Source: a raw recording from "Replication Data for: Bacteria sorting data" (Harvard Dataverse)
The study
Deterministic lateral displacement (DLD) uses a microfluidic pillar array to sort particles by effective size. The deposit holds all videos and images of group A Streptococcus taken inside device 1 of the paper, and in batch. The species is non-motile, so movement is passive; whether the bacteria were alive is not recorded.

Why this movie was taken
It is one of several short clips of passages along pillar rows; others show two outlets and an outlet reservoir. It was not chosen for an event. Flow runs left to right, apparently in the array section with the first critical diameter (inferred from the authors' label). The large fixed circles are pillars; small moving objects are bacteria or clusters (inferred). Top: transmitted light, probably brightfield. Bottom: the same frames, lightly smoothed, with static background and pillar vibration subtracted; mid-grey is no change, dark and bright are optical contrast, and faint pillar outlines are artefacts. No stain or stimulus is recorded. All 82 frames are shown, cropped by the authors to about two pillar rows, JPEG-compressed and enlarged 2x. The file name says 40X; frame interval, scale, strain and flow rate are unknown.

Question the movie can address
What path does any object carried by the flow take relative to the pillar rows, and do its shape or orientation change on the way?

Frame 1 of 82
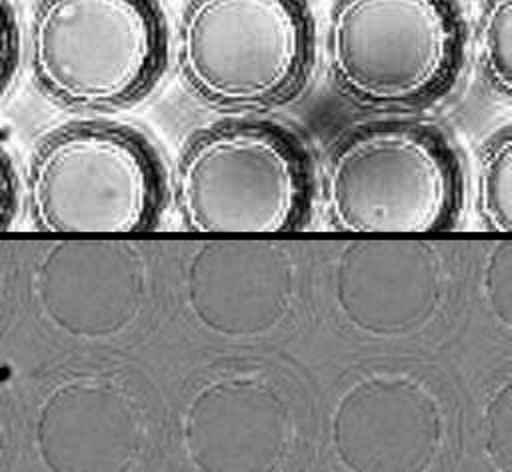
The travellers here are group A Streptococcus, non-motile cocci that are known to divide mostly along one axis and often stay joined, giving single cells, pairs, chains or clumps. With no motor of their own, they go where the liquid takes them, so their route depends on size, shape and orientation. In deterministic lateral displacement, a particle whose effective radius fits within the fluid stream nearest a pillar follows that stream and eventually zigzags between rows. A larger one is pushed out of it by the pillar and keeps bumping along the same row [PMC8951003]. A chain complicates this, because its effective size depends on whether it travels end-on, lies across the flow or tumbles. The movie can therefore test whether a passing object stays in its lane and keeps its form.

At this moment one object, probably a streptococcal cell or small cluster, is just entering at the upstream edge, in the lane between the two rows and closer to the lower one. It is compact and strongly contrasting against the subtracted background, but the edge of view cuts it off, so its full length, orientation and cell number cannot yet be read. It may not be alone: two much fainter marks lie ahead in the same lane, one about two of its widths away and one at the mouth of the second gap. A single frame cannot show whether the liquid carries them.

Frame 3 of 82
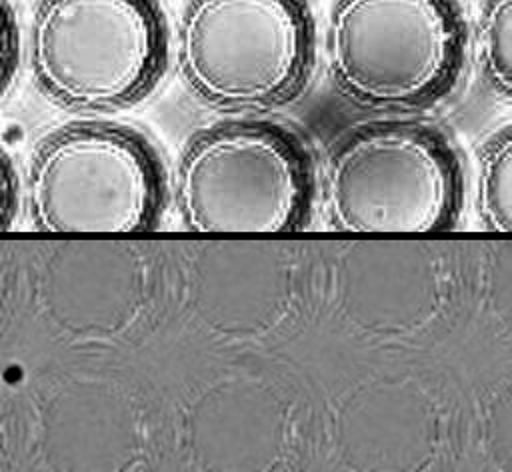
The streptococcal particle is drifting slowly downstream through the open pore between pillar columns and has now come almost fully into view. It has moved less than its own width and shows no clear sideways shift, as expected for a passive body in the wider part of the lane, where the liquid should be slower than in the narrow gap ahead.

The particle is compact, so a long chain lying in the image plane is unlikely. In transmitted light it looks slightly uneven and tilted, perhaps two lobes, which would fit a pair or a small clump, but the edge of view may still clip its trailing side, a chain seen end-on is not excluded and single cells cannot be resolved. It appears roughly a third to two-fifths as wide as the gap, though blur and smoothing make that only a rough guide.

Its centre lies close to the level of the next lower pillar's top, so the flow must lift it over that pillar or carry it below. Neither has happened yet.

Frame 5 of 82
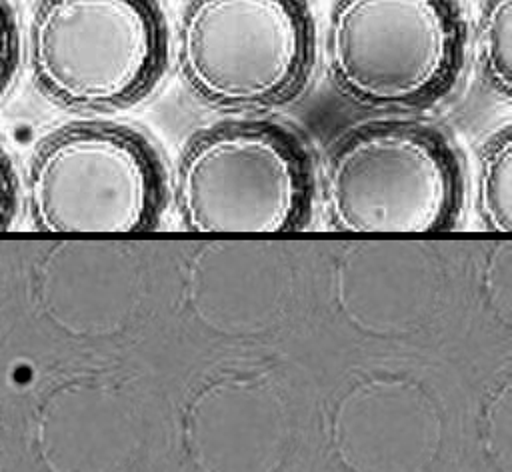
The streptococcal particle is still being carried passively downstream toward the upstream shoulder of the next lower pillar. It advanced about half its own width in two nearly equal steps, so the liquid around it has not yet sped up noticeably. It has kept its level between the rows, meaning that the streamline it follows has not visibly bent around the pillar. Whether it is lifted into the gap or drawn below remains open.

Now clear of the edge of view, the particle is nearly round, only about 15% longer than wide, and it keeps that form over these two frames. The stronger tilt seen just before was probably exaggerated by clipping at the edge, so rotation has no firm support yet. Nothing suggests that cells have separated from it. The two much fainter marks ahead have also moved downstream since the start, so they too are probably small bodies carried by the liquid.

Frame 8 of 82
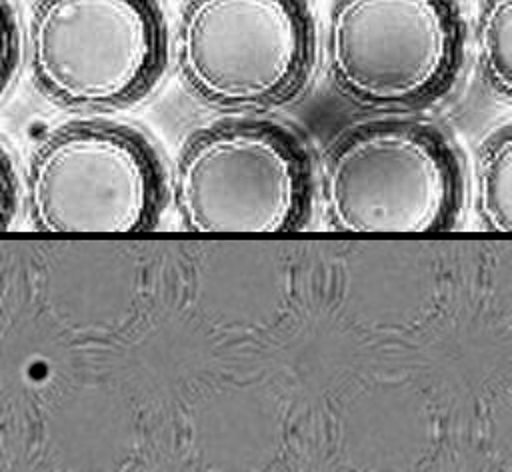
The liquid has begun lifting the streptococcal particle over the lower pillar, so the route into the gap between the rows now looks much more likely than the one below. Over three frames it travelled a little less than its own width downstream in nearly even steps, and rose by roughly a fifth of its width, mostly in the later steps. A non-motile body has no means to steer, so this rise probably traces streamlines bending around the pillar's upstream shoulder. Direct pushing by the wall seems less likely, because the particle still appears to clear the pillar, although the dark optical rim hides the exact wall. It has not yet sped up clearly, which fits a position still short of the narrowest part.

The particle stays compact and in one piece. Its uneven lower side in transmitted light coincides with the pillar's fringes, while the subtracted view shows little change, so the earlier hint of rotation gains no support.

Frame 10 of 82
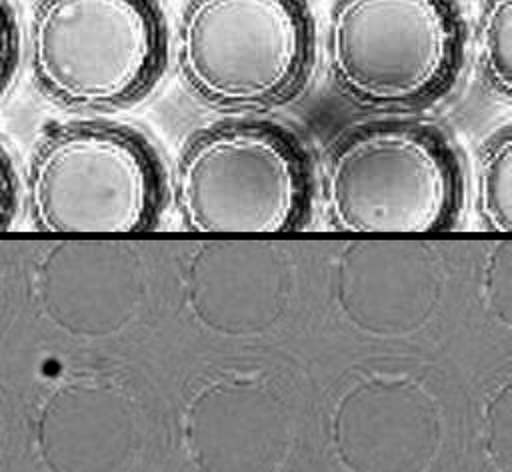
The flow is now carrying the streptococcal particle onto the upstream shoulder of the lower pillar and into the mouth of the gap, which makes the route below that pillar very unlikely. It moved about three-quarters of its width downstream in two steps, each roughly a quarter longer than the previous ones, so the liquid is beginning to speed up as the passage narrows. It rose by roughly a sixth of its width, and its path climbs at about the same angle as before. This fits a passive body following liquid that bends around the pillar.

The particle is still closing on the pillar, and in transmitted light it now merges with the pillar's dark rim. Because that rim hides the true wall, I cannot tell whether a film of liquid still separates them or whether the pillar has begun to push it. This encounter is where effective size should start to matter: the particle remains on the lower side of the gap, and its level on leaving will say more. It stays compact and intact, without convincing rotation.

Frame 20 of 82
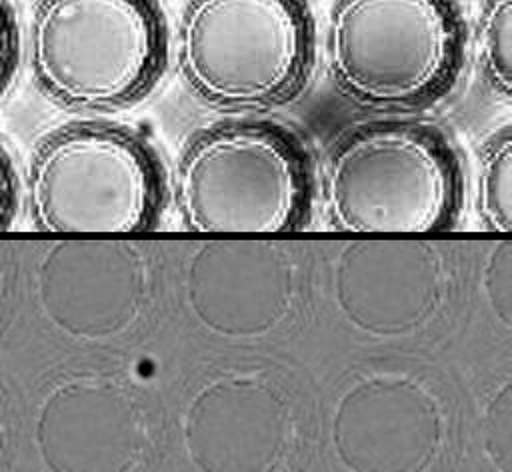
The streptococcal particle has now passed through the gap over the lower pillar and is carried into the next pore, which settles the route. It reached about two-thirds of its width per frame in the narrowest part, more than twice its pace in the first pore, then slowed again beyond it. This is expected of a passive body where the same liquid is squeezed through a smaller opening.

It rose by about a quarter of its width to a crest over the pillar, on the lower side of the gap, then sank by roughly as much as the liquid spread out again. It leaves roughly a seventh of its width higher than it approached at the same distance from the pillar. That could be a small push from the wall, but one passage cannot separate bumping from simply following the stream.

The particle is compact and intact. Its smaller, angular look inside the gap was probably pillar fringes, as the round form returned beyond them. It has also caught up with the nearer of the two fainter marks, which crossed the same gap ahead of it more slowly. That body probably travels in slower liquid, perhaps at another depth.

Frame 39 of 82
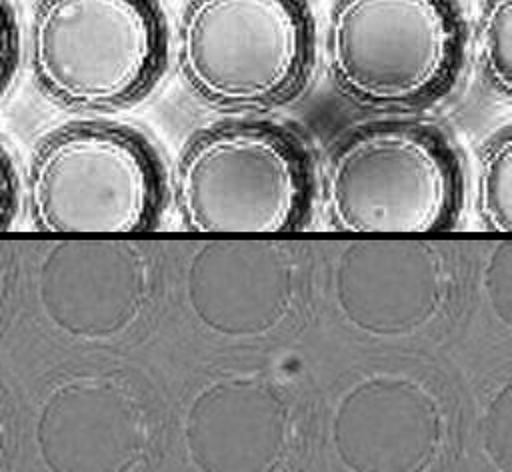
The streptococcal particle has been carried over a second lower pillar, advancing almost exactly one pillar spacing while staying in the same lane. The flow again sped it up, nearly threefold from pore to gap, then slowed it beyond. It rose by about half its width to a crest and sank only partway so far. Its slightly higher level than after the first pillar is mostly the pillar row's own slight upward tilt downstream. Two passes without dropping below the row fit bumping, but also the stretch between zigzags of a smaller particle.

Approaching this pillar, the particle looked oval, its leading end tilted up by roughly 40 degrees, more steeply than its own path. A pair or short chain turning in shear would probably look like this, so it may not be spherical. Its contrast then fell sharply in the gap and is only beginning to return. Pillar fringes and a dimmer background explain at least part of this; a depth shift or further turning could add to it.

No fragment is seen separating. The slow faint body it caught up with fell behind, which could be mistaken for shedding. Another faint body, more than one spacing ahead, rose toward the fourth pillar and left view.

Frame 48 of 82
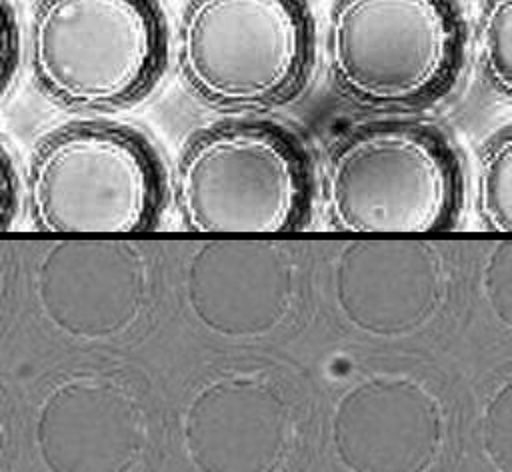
The flow has carried the streptococcal particle through the open pore and is now lifting it toward the gap over a third lower pillar. It sank by roughly a quarter of its width as the stream spread out, levelled off, then began to rise at the next upstream shoulder. Its advance was slowest in mid-pore and quickened in the last steps. At its lowest its centre stayed above the top of that pillar, so a drop below the row now looks unlikely here. Allowing for the row's slight tilt, it returned to almost the same level as in the previous pore, as bumping predicts, although a particle between zigzags could look alike over so few pillars.

The particle is compact and slightly oval along the flow, becoming rounder by the end. It still looks paler in the subtracted view because this pore is only about a third as bright as the first ones; relative to that background it is as dark as before, so cell loss is unlikely. The slow faint body now trails behind it.

Another much fainter object has entered upstream in the same lane, perhaps a smaller streptococcal unit or one at another depth.

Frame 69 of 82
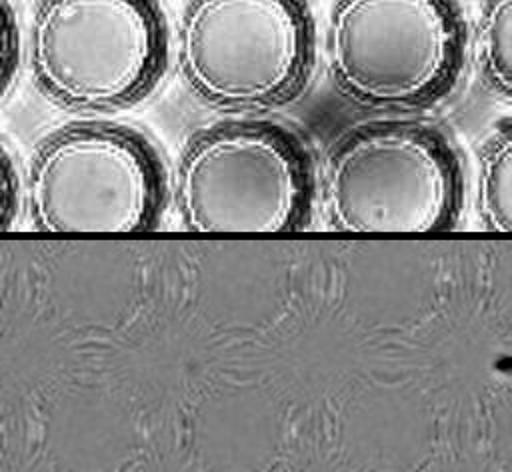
The flow has carried the streptococcal particle over the third lower pillar and on to the fourth, where the edge of view now cuts it off, still in its lane and in one piece. It averaged a little over half its width per frame across the gap, then fell back to about a third in the pore. Once the row's upward tilt is allowed for, it returned within a few percent of its width to its level in the two previous pores. A repeated return to one level fits bumping better than steady drift across the lane, but so few pillars could also fall within the stretch between zigzags.

In the gap the particle briefly looked like two spots stacked across the stream, then one again. An unrelated object in another clip of this device splits the same way beside pillars, so this is probably pillar optics rather than cells parting. In the last pore it was oval, at first almost along the flow and then tilted up by 10-20 degrees, less than before the second pillar. That difference favours a pair or short chain turning, though pillar optics could contribute.

The faint follower is truly carried: it advanced just over one pillar spacing in the same lane, up to about a tenth faster than the first particle over the same stretch. Its weaker contrast may mean a smaller body or a different depth.

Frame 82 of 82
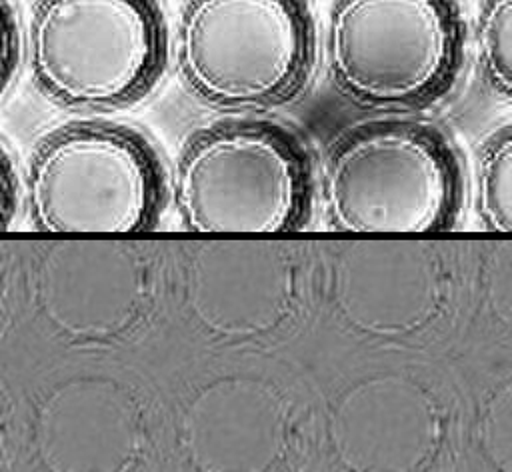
The flow has now carried the streptococcal particle out of view. Within the field it crossed three lower pillars in the same lane and reached the fourth without dropping below the row. Its return to one level relative to the row favours bumping, but too few pillars are visible to exclude the stretch between zigzags. It stayed compact with no visible break-up, and its oval form, tilted differently on two approaches, remains the best sign of a pair or short chain.

The liquid is still moving. The faint follower crossed the gap over the second lower pillar and reappears in the pore beyond it.

Another faint mark drifts toward the fourth pillar, rising slightly, at about three-quarters of the first particle's pace over the same stretch. It is too far ahead to be the follower. Its path continues that of the slow faint body that was just ahead at the start, was overtaken after the first pillar and has trailed since. Such steady carriage over three pillars makes subtraction residue unlikely, and it is probably not a piece shed by the first particle. It may be a small streptococcal unit in slower liquid, perhaps near the floor or ceiling.

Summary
Non-motile streptococci move only as the liquid moves them, and their size, shape and orientation should decide which streamlines they can follow past a pillar. One compact streptococcal particle, probably a pair, short chain or small clump, entered between the rows at frame 1. The flow lifted it onto the first lower pillar by frames 8–10 and carried it through the gap into the next pore by frame 20. It crossed the second lower pillar by frame 39, approached the third at frame 48, and reached the fourth at the edge of view by frame 69. It had left by frame 82. At each gap it sped up two- to threefold, as squeezed liquid should make it, and it rose and sank with the bending stream. Much fainter bodies shared the lane: one left ahead of it by about frame 36, a slow one was overtaken after the first pillar, and one entered behind it at about frame 44. Nothing visibly stuck, broke up or grew.

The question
Partly answered. The particle's path is clear: it stayed in one lane, just above the lower row, over three pillars without dropping below it (frames 5, 20, 39, 48 and 69). The pillar row tilts slightly upward downstream. Relative to the row, the particle rose about a seventh of its width at the first pillar, then returned to nearly the same level after the second and third. That favours bumping over steady drift. It is not proof, because three pillars may all lie between two zigzags. Shape is less certain. The particle stayed compact and intact but looked oval before the second pillar (tilted about 40 degrees) and in the pore before the fourth (up to about 20 degrees), and rounder at frames 5 and 48. This suggests changing orientation, though pillar optics contribute: they probably made the double image in the third gap and part of the fading in the second.

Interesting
The particle's oval outline was tilted differently on two approaches. Fringes alone should look similar beside similar pillars, so a pair or short chain turning in shear is plausible, and turning would change its effective size near the pillar. I am moderately unsure. Faster, higher-magnification imaging with a membrane or DNA stain, compared with rigid spheres, would test this.

The faint follower kept a similar, slightly faster pace in the same lane but had far weaker contrast (frames 44–82). It may be a smaller streptococcal unit, so units of different size could share a lane over this short distance. That it was carried is fairly sure; its size is not, because depth also alters contrast. Focus stacks and tracking over a whole zigzag period would help.

The slow faint body moved at about three-quarters of the first particle's pace throughout. It began just ahead, was overtaken between about frames 18 and 36, and trailed afterwards, so it only resembles a shed fragment. Being passed in the same lane suggests another depth, perhaps slow liquid near the floor or ceiling, where adhesion could begin. I am fairly sure it was carried, but less sure of its depth or identity, because the first particle hides it during the overtaking. Fluorescent cells imaged at several depths would test it.

